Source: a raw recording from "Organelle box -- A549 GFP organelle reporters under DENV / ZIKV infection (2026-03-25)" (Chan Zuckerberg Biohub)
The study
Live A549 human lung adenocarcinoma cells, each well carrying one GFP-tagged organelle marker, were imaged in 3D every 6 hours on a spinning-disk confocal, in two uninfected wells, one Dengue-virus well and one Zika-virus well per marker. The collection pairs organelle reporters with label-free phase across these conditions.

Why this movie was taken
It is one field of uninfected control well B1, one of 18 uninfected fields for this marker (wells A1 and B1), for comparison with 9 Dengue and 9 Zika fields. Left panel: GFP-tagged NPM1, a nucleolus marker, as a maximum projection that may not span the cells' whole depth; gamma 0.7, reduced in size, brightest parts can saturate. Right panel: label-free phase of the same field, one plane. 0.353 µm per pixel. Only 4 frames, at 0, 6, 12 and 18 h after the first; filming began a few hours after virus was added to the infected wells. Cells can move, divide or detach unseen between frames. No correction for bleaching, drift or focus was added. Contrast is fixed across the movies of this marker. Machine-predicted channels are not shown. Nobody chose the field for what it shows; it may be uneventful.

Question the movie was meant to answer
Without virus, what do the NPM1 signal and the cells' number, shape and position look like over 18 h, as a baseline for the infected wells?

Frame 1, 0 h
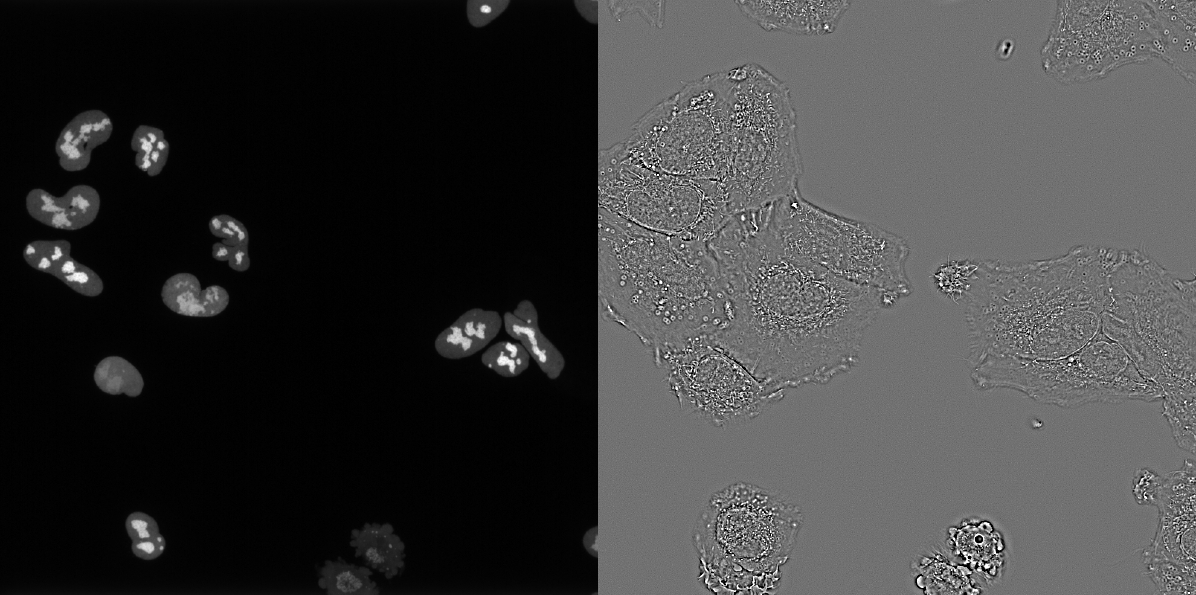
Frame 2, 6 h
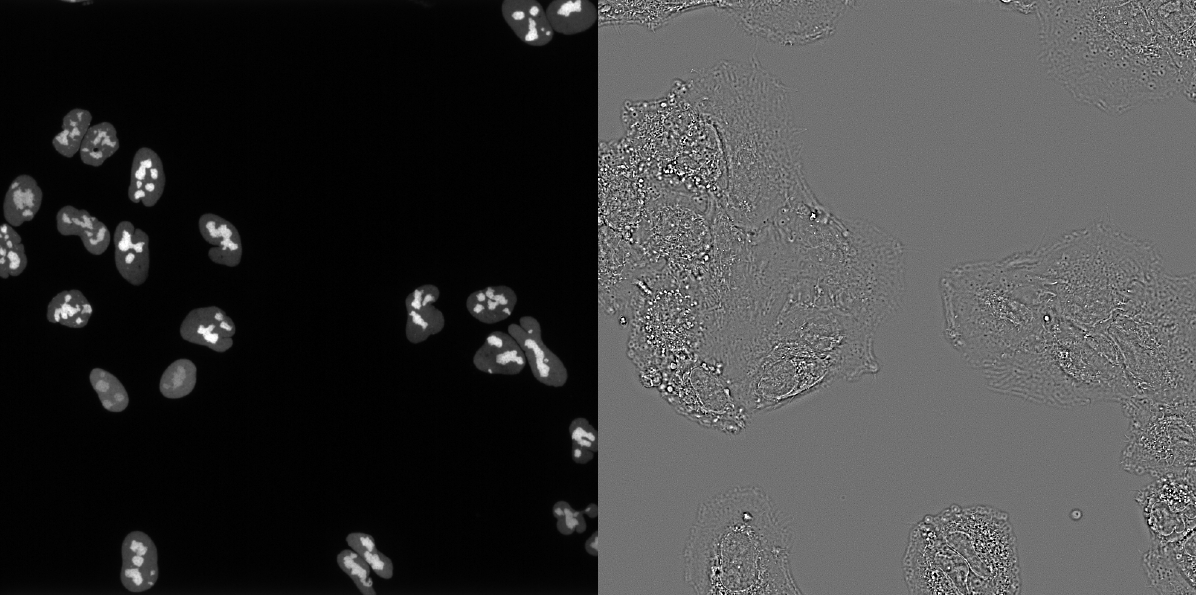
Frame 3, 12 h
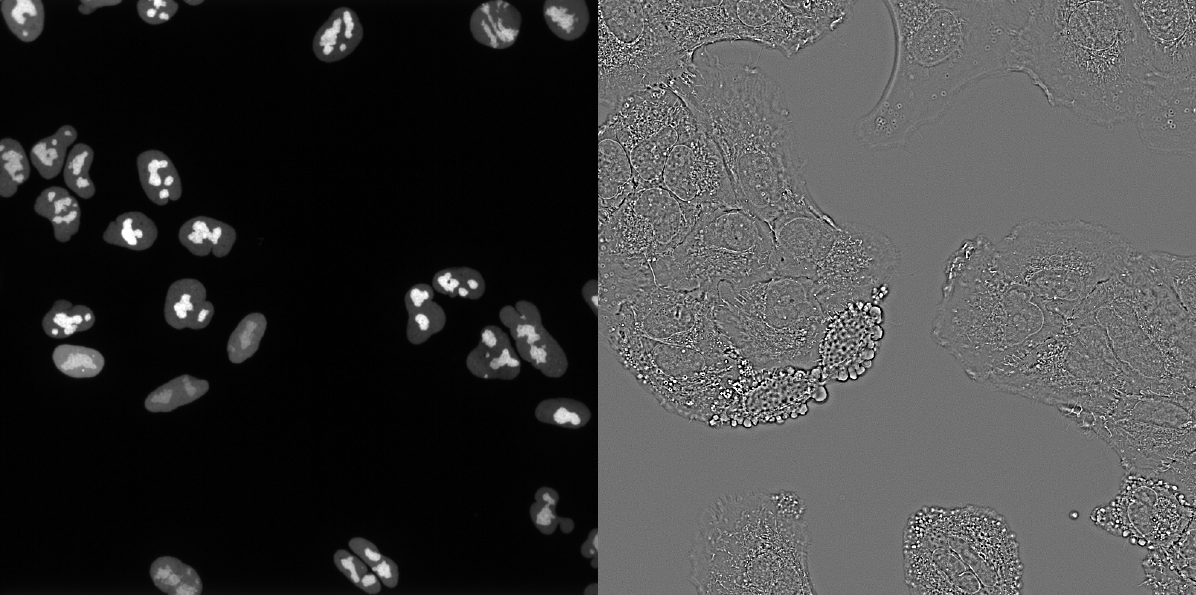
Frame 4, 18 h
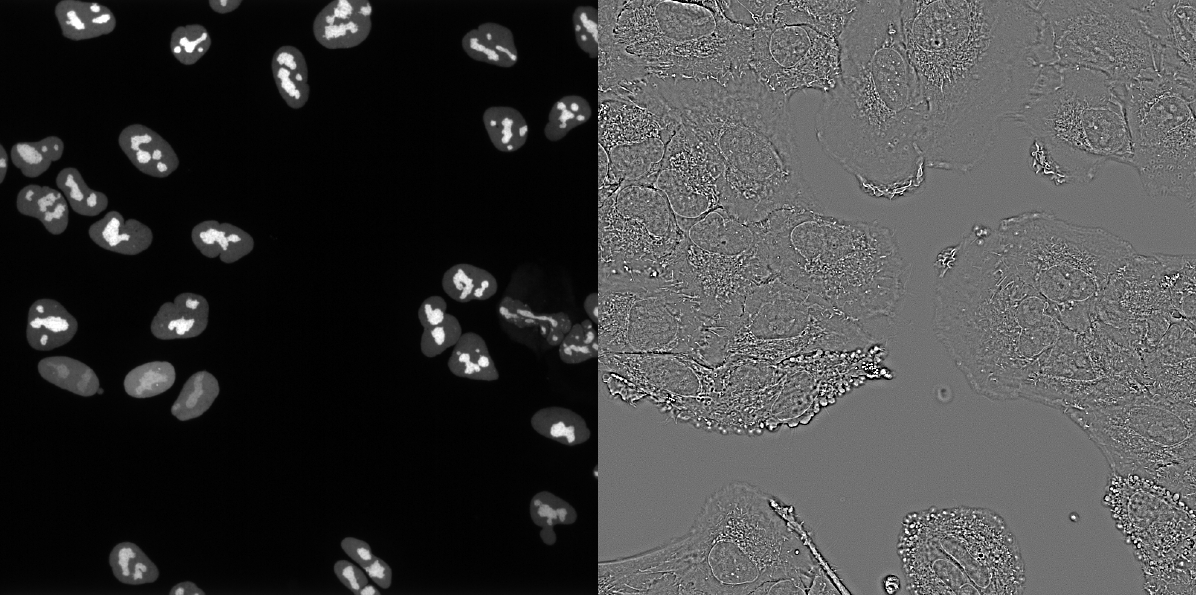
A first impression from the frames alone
NPM1 enters the cytoplasm around a crumpled nucleus that still holds strand-like nucleoli. Seen: at 18 h dim NPM1 fills the cell around a smaller, multilobed nucleus whose nucleoli are drawn into strands. The large nucleus there at 12 h already had relatively diffuse, modest-contrast nucleoli. Inference: envelope rupture with retained nucleoli fits, since bound NPM1 would stay while the mobile pool leaks. The weaker contrast at 12 h also fits approach to mitosis, which would make the 18 h state recent exit with incomplete import. The unequal neighbour argues against this without excluding it. Early death is another option.

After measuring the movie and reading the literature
One leaky nucleus, possibly after cell division
In one uninfected cell a nucleolus protein is spread dimly through the whole cell around a crumpled nucleus, and the measurements fit, without proving, a nucleus that is leaking soon after its cell divided.

What cannot be settled comes first: with four frames six hours apart and no lineage, DNA or envelope marker, neither division nor envelope rupture is directly tested.

Seen: NPM1 normally sits in nucleoli with a mobile nucleoplasmic pool. At 18 h one right-hand cell has it throughout its cytoplasm, 17-23 units at the brightest patches against 1.6-1.8 in neighbours, beyond the glare beside ordinary nuclei. Its nucleus is lobed, with rope-like nucleoli. That part of the finding stands.

The first reader favoured rupture and used the unequal neighbour against division. At 12 h the nucleus was the largest single one in the frame, had grown from 1753 to 2364 px and lost nucleolar contrast, as before mitosis but not specifically. At 18 h the crumpled cell holds 62% of the earlier signal, whereas the one available leakage control keeps 88-89%. A new lobed nucleus beside it has at least 236k, bringing the pair to 107%. The same arrangement recurs in uninfected1_2 at 18 h, with cytoplasm at 18.3 and 3.25 against 1.86 elsewhere. Two candidate pairs among 7 strand-bearing sightings make recent division my leading reading, about 60%.

Several results count against it. In 3 of 3 exit pairs measured separately, sister cytoplasms were equal (9.4/8.7, 24.8/26.0, 42.6/41.6), while these differ several-fold. The early-G1 focus count gave no support and failed its own control. Signal conservation was poor in the second candidate pair. No midbody was found. So either one daughter is defective or the two are not sisters and the nucleus ruptured in interphase, about 33%.

Leakage may also occur without division: one apparent cell in a Zika well leaks at 0 h, is nuclear-only at 6 and 12 h, and leaks again at 18 h. This is one cell, identity inferred.

Could the data processing produce it? A maximum projection can merge overlapping layers, make a nucleus look crumpled and distort signal totals, and the neighbour is cut by the edge; so the sums are approximate. Neither projection nor gamma creates a haze confined by one cell's borders. Bottom-edge glow lies well away.

Strand-bearing leaky nuclei were seen in 4 of 5 other movies, all 3 uninfected ones included, so virus is not needed for the state; frequencies were not compared.

Spontaneous, repeated, survivable rupture is known (PMC4962089), as are rupture-prone blebs soon after mitosis (PMC13761373). What is left as new is the NPM1 view in unperturbed A549 and a possible inequality between daughters. The record reports nothing on it.

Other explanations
1) Interphase envelope rupture without division, about 33%. FOR: rope-like nucleoli kept; flat attached cell; mismatch with 3 of 3 exit pairs; in ZIKV_4 what appears to be one multilobed cell is leaky at 0 h, nuclear-only at 6 and 12 h and leaky again at 18 h, n=1, infected well, identity inferred. AGAINST: signal falls to 62% where that control keeps 88-89%, and a new nucleus appears. The control is one cell, two events. 2) Division with normal but asynchronous import: about 20 of the 60 points; weakened by the 3 of 3 matched pairs. 3) Neighbour arrived from beyond the edge: not excluded, would remove the sister argument. 4) Early death, about 4%: cell stays flat, no fragmentation or detachment, but no later frame exists. 5) Glare, bleaching or display artefact, under 3%: haze follows cell borders, neighbours show none.

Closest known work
Nearest, PMC4962089 (opened, passages): spontaneous, repetitive, non-lethal ruptures; wild-type HT-1080 ruptured in 5-10%, recovery averaging 23 min. Same: compartment loss, deformation, recovery. Differs: other cells, minute intervals, separate chromatin marker, no NPM1. PMC13761373 (opened, passages): blebs form typically within 12 h after mitosis; wild-type MEF blebs rupture 2.2 times on average. Same: misshapen nuclei after mitosis and repeated rupture. Differs: MEF, NLS-GFP, blebs. PMC10933478 (opened, passages): U2OS reporter that separates interphase rupture from post-mitotic nuclei, the ambiguity here. PMC10329659 (opened, passages): A549 among lines under confinement; severe protrusions hardly seen outside U251MG; not spontaneous leakage. PMC11123513 and PMC4032110 (abstracts only): mitotic reassembly and repair; B23 at the mitotic chromosome periphery. Left as new: only the NPM1 readout in unperturbed A549 and two unproven unequal pairs.

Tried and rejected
Small-focus counting as an early-G1 test: crumpled nucleus 5.1, neighbour 3.1 per 1000 px, frame median 4.8; recognised exit nuclei only 6.8-10, other nuclei up to 12.8 in the main frame. It fails its positive control; taken at face value it does not support early G1. Box sums in a check that include neighbours are replaced by outlined sums. Conservation in uninfected1_2 was poor: candidate daughters summed well above the suspected 350k parent, so conservation is weak evidence. Midbody search inconclusive. Haze detector also picks up bottom-edge glow and splits the main cell into three pieces, so the raw 86 detections are not a cell count. DENV against uninfected frequency not compared: too few fields.

